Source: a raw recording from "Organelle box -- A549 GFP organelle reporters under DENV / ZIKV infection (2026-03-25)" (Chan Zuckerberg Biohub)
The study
Live A549 human lung adenocarcinoma cells, each well carrying one GFP-tagged organelle marker, were imaged in 3D every 6 h on a spinning-disk confocal in two uninfected wells, one Dengue-infected and one Zika-infected. The collection allows organelle markers to be compared across these conditions.

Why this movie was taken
It is one field of uninfected control well A3, one of 15 uninfected fields with this marker. Nobody chose it for what it shows. Left: GFP-tagged ACTB, a marker for the actin cytoskeleton, as a maximum projection that may not span the whole cell depth. Right: label-free phase of the same field, one plane, reconstructed from brightfield. No channel reports infection, and the predicted nucleus and membrane channels are not shown. There are only 4 frames, at 0, 6, 12 and 18 h after the first; 0.353 µm per pixel. Cells can move, divide or detach unseen between frames. GFP is reduced in size and shown with gamma 0.7 and fixed contrast, so the brightest parts can saturate. Bleaching, drift and focus are not corrected. Fields of one well may overlap and are not independent replicates.

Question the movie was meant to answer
Without virus, what do the cells' number, arrangement, shape and ACTB signal look like over 18 h, as a baseline for the infected wells?

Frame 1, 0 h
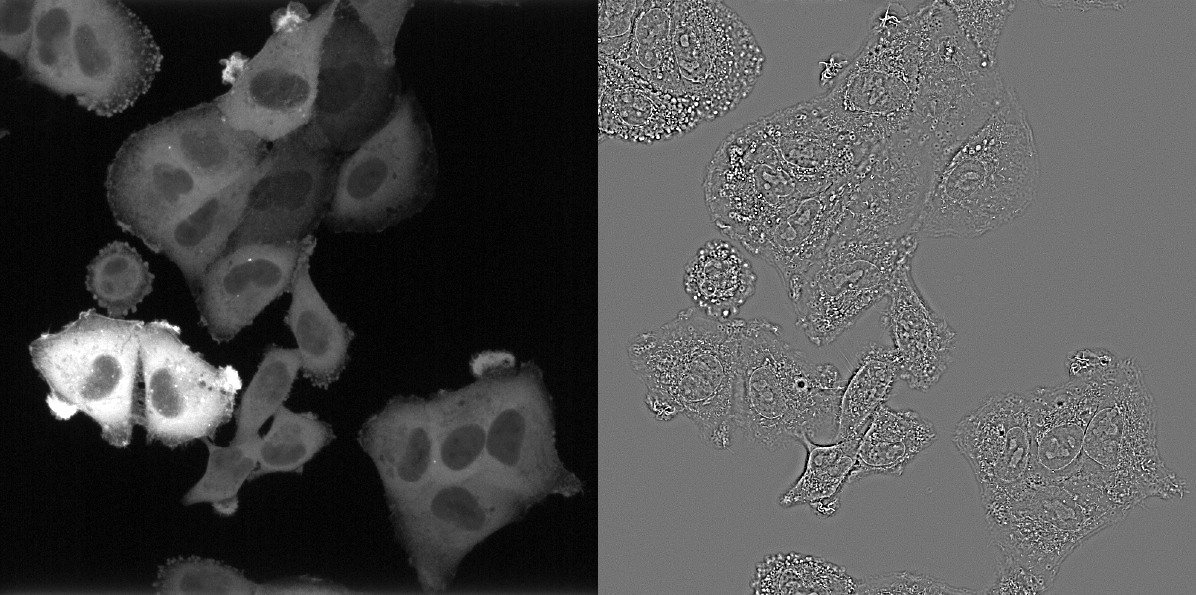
A549 cells are lung adenocarcinoma cells that keep an epithelial habit, attaching to the substrate and to each other in islands. Their shape depends on actin cycling between soluble monomers and filaments: branched networks push the edge outward, while actomyosin cortex and bundles pull on adhesions and junctions. GFP-ACTB reports both pools, so a diffuse signal cannot be read as filaments. This uninfected well asks how much cells move, divide and reshape over 18 h without virus.

At the start, the cells form spread islands over about half of the field, leaving open substrate to migrate and proliferate into. ACTB fills the cytoplasm and is low in the nuclei, fitting a large soluble pool and the known export of actin from nuclei. Few stress fibres are resolved; ACTB concentrates instead in knobbly margins and compact edge tufts, probably ruffles or blebs. Two adjoining cells are four to five times brighter than typical cells, probably sisters inheriting high expression, and fine ACTB threads span the cleft between them, either retraction fibres or intercellular protrusions. At the other extreme, phase shows a cell with a clear nucleus but no detectable ACTB in the cluster cut by the field corner, so the marker does not reveal every cell. One isolated cell is rounded with a beaded rim, but its visible dark nuclear areas argue against metaphase; it may be weakly attached, stressed or newly divided. Cell-to-cell brightness therefore varies widely even without infection.

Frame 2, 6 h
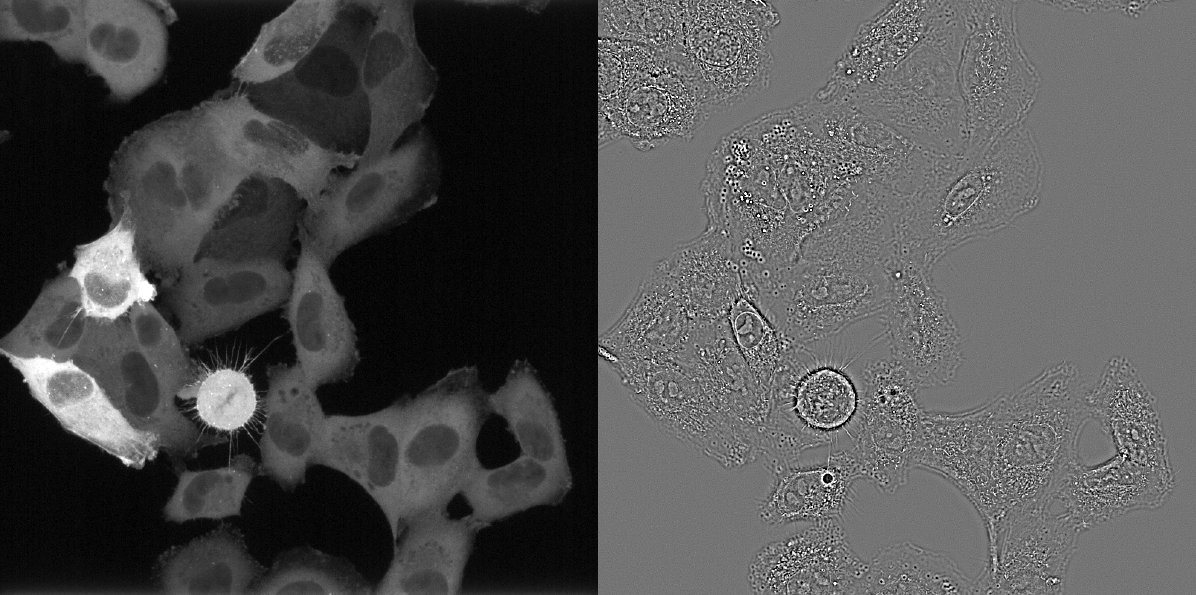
One cell has entered mitosis: it is a smooth ball about 21 µm across with a dark bar at its centre, where ACTB is excluded, probably a metaphase plate seen edge-on. In other adherent cells, Ect2–RhoA activity builds a stiff actomyosin cortex [PMC3763371] while focal adhesions are dismantled, leaving actin-rich retraction fibres that hold the cell in place and help position the spindle [PMC9106588]. The radiating ACTB threads fit such fibres. Rounding alone probably does not explain its brightness: it matches the very bright interphase cells at about four times the typical cell signal, whereas mitotic cells in another field of this well reach only about 1 to 1.5 times. It therefore probably belongs to the high-expressing group.

That makes three very bright cells where there were two, since two very bright interphase cells also flank dimmer cells. One of the original pair may have divided unseen, or a bright cell entered at the nearby field edge. If the interphase cells are the earlier pair, they lost contact and became narrower as neighbours moved or spread between them. The isolated rounded cell is no longer recognisable; it may have spread.

The lower island has opened into arms around cell-free gaps and joined nearby cells, with smooth concave edges suggesting contractile tension. Many margins are less knobbly, so the earlier protrusions were probably transient. Uninfected cells therefore remodel substantially within 6 h.

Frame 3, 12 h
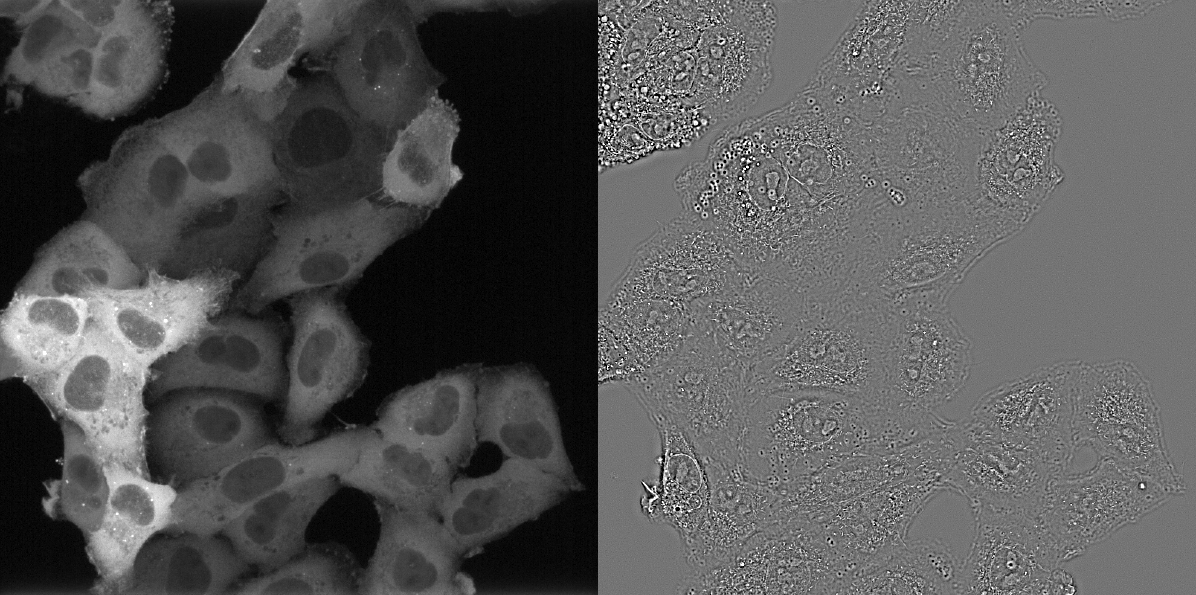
The mitotic cell has left its rounded state: no ball remains at its former site, and flat interphase cells now cover it. It probably divided and its daughters respread as cortical tension fell and adhesions re-formed, but cytokinesis fell between frames. The cells now at that site are about four times dimmer than the mitotic cell was, so they are unlikely to be its daughters.

Four very bright cells now form a chain. The simplest guess is that a single division produced the increase: the two bright interphase cells persist, and the bright mitotic cell has become two daughters that inherited its high ACTB expression and moved in beside them. Which two are the daughters is unclear, and entry from the nearby field edge remains possible. The uppermost cell on the open side extends a broad, frayed lamella over or beside its dimmer neighbours, with fine ACTB fibres running toward the edge, consistent with active protrusion.

Elsewhere, spreading cells have cut the largest gap beside the lower island to about a third of its area and nearly halved another, so its opening was partly reversible. At the outer margin, a compact, brighter cell with a knobbly edge, and renewed beads along the corner cluster, show that such protrusions still arise without virus. Proliferation and crowding are thus part of the baseline.

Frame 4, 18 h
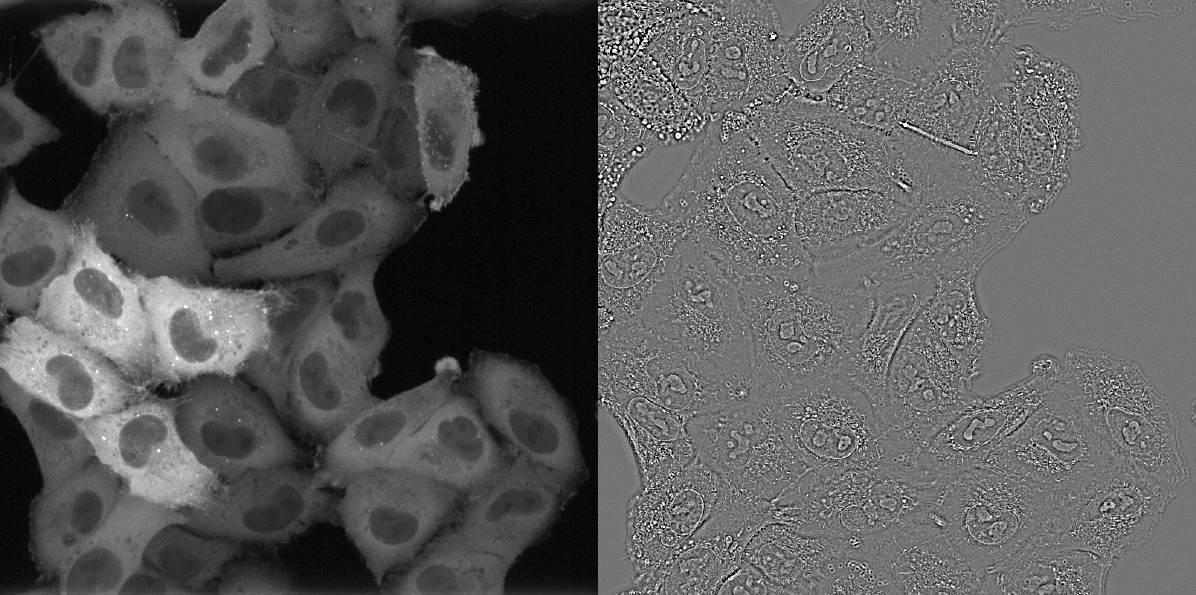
The islands are knitting into a more continuous sheet that now covers about four fifths of the field: the smaller opening in the lower island has closed, and the corner cluster now touches the main group. Cells probably closed the smaller opening by lamellar spreading and then adhering to one another. The larger one has filled differently: it is still dark for ACTB, but phase shows granular cytoplasm there, so a cell without detectable ACTB has probably moved in, perhaps from beyond the field edge. Crowding from division and such entry probably helps. No cell is visibly in mitosis, but 6 h sampling can miss one.

The very bright cells still number four, so this patch shows no net gain, but its chain has become a compact cluster. They now meet across narrow clefts spanned by fine ACTB threads, and fringed ACTB tips overlie dimmer neighbours, so they are probably still exchanging contacts. Their signal has fallen by about a quarter since 0 h while ordinary cells stayed level, which argues against simple bleaching and may reflect thinning as they spread or dilution of the reporter. Their bright ACTB puncta persist; these could be actin patches or overexpression aggregates.

At the outer margin, what is probably the same compact cell has lengthened but keeps its beaded rim. Its protrusive state thus seems to last for hours, unlike a tuft on another marginal cell at 12 h, which has gone. Baseline cells become crowded and rearrange without widespread rounding or loss.

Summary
A549 cells hold an epithelial sheet together by balancing actin-driven protrusion against contractile tension, cell adhesion and division. At 0 h the uninfected cells formed separate islands, with ACTB mostly diffuse in the cytoplasm, low in nuclei and concentrated in knobbly margins and edge tufts.

By 6 h the lower island had opened around cell-free gaps with smooth concave edges, suggesting tension. One very bright cell had rounded in mitosis, with ACTB excluded from a probable metaphase plate and ACTB threads radiating outward, probably retraction fibres.

By 12 h no ball remained. The cell probably divided and its daughters respread, although cytokinesis went unseen. Four very bright cells were present where there had been two in interphase and one in mitosis, as a single division would give.

By 18 h the lower gaps were filled, one by spreading ACTB-labelled cells and the larger by a cell without detectable ACTB; the islands were joining, and the bright cells had clustered. The epithelium thus became more continuous through migration, spreading and probably proliferation, while remodelling individual cell edges.

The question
The movie answers partly. Visible nuclei, counted by eye, rose from roughly two dozen at 0 h to about 35 at 18 h, and cells spread from about 52% to 80% of the field, but division and entry at the field edges cannot be separated. A few cells carry no detectable ACTB, so counts from this marker alone fall short. Separate islands (0 h) opened and rearranged (6 h), refilled (12 h) and became a crowded, more continuous sheet (18 h). Most cells stayed flat and polygonal or elongated, with one clear mitotic rounding at 6 h. ACTB stayed mainly diffuse, with edge enrichment and wide cell-to-cell variation throughout; ordinary cells kept a steady signal, so bleaching was not evident. There was no widespread rounding or loss. One field, 6 h gaps and saturating GFP cannot give division rates, quantitative filament levels or a population baseline.

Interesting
1. Very bright ACTB cells number two at 0 h, three at 6 h counting the mitotic one, and four at 12 and 18 h, close together. Inherited expression explains the last step with one division (moderately sure); whether the third cell came from an unseen division or the field edge is unknown. Their signal fell by about a quarter over 18 h while ordinary cells stayed level, perhaps through spreading or reporter dilution. Denser imaging with lineage tracking and volume measurement would test this.

2. A compact marginal cell keeps a beaded, ACTB-rich rim at 12 and 18 h while nearby cells spread. It could be blebbing under high cortical tension, ruffling or under stress; that it is the same cell is probable, the mechanism uncertain. Minute-scale imaging, myosin and membrane markers, and ROCK or Arp2/3 inhibition would distinguish these.

3. Phase shows clusters of ring-like vesicles in the main island, already present at 0 h, clearest at 6 and 12 h and fewer at 18 h. They could be lipid droplets, macropinosomes or lamellar bodies; their presence is fairly sure, their identity unknown and their apparent loss possibly focal. Neutral-lipid dye, dextran uptake and ABCA3 labelling in z-stacks would test this.

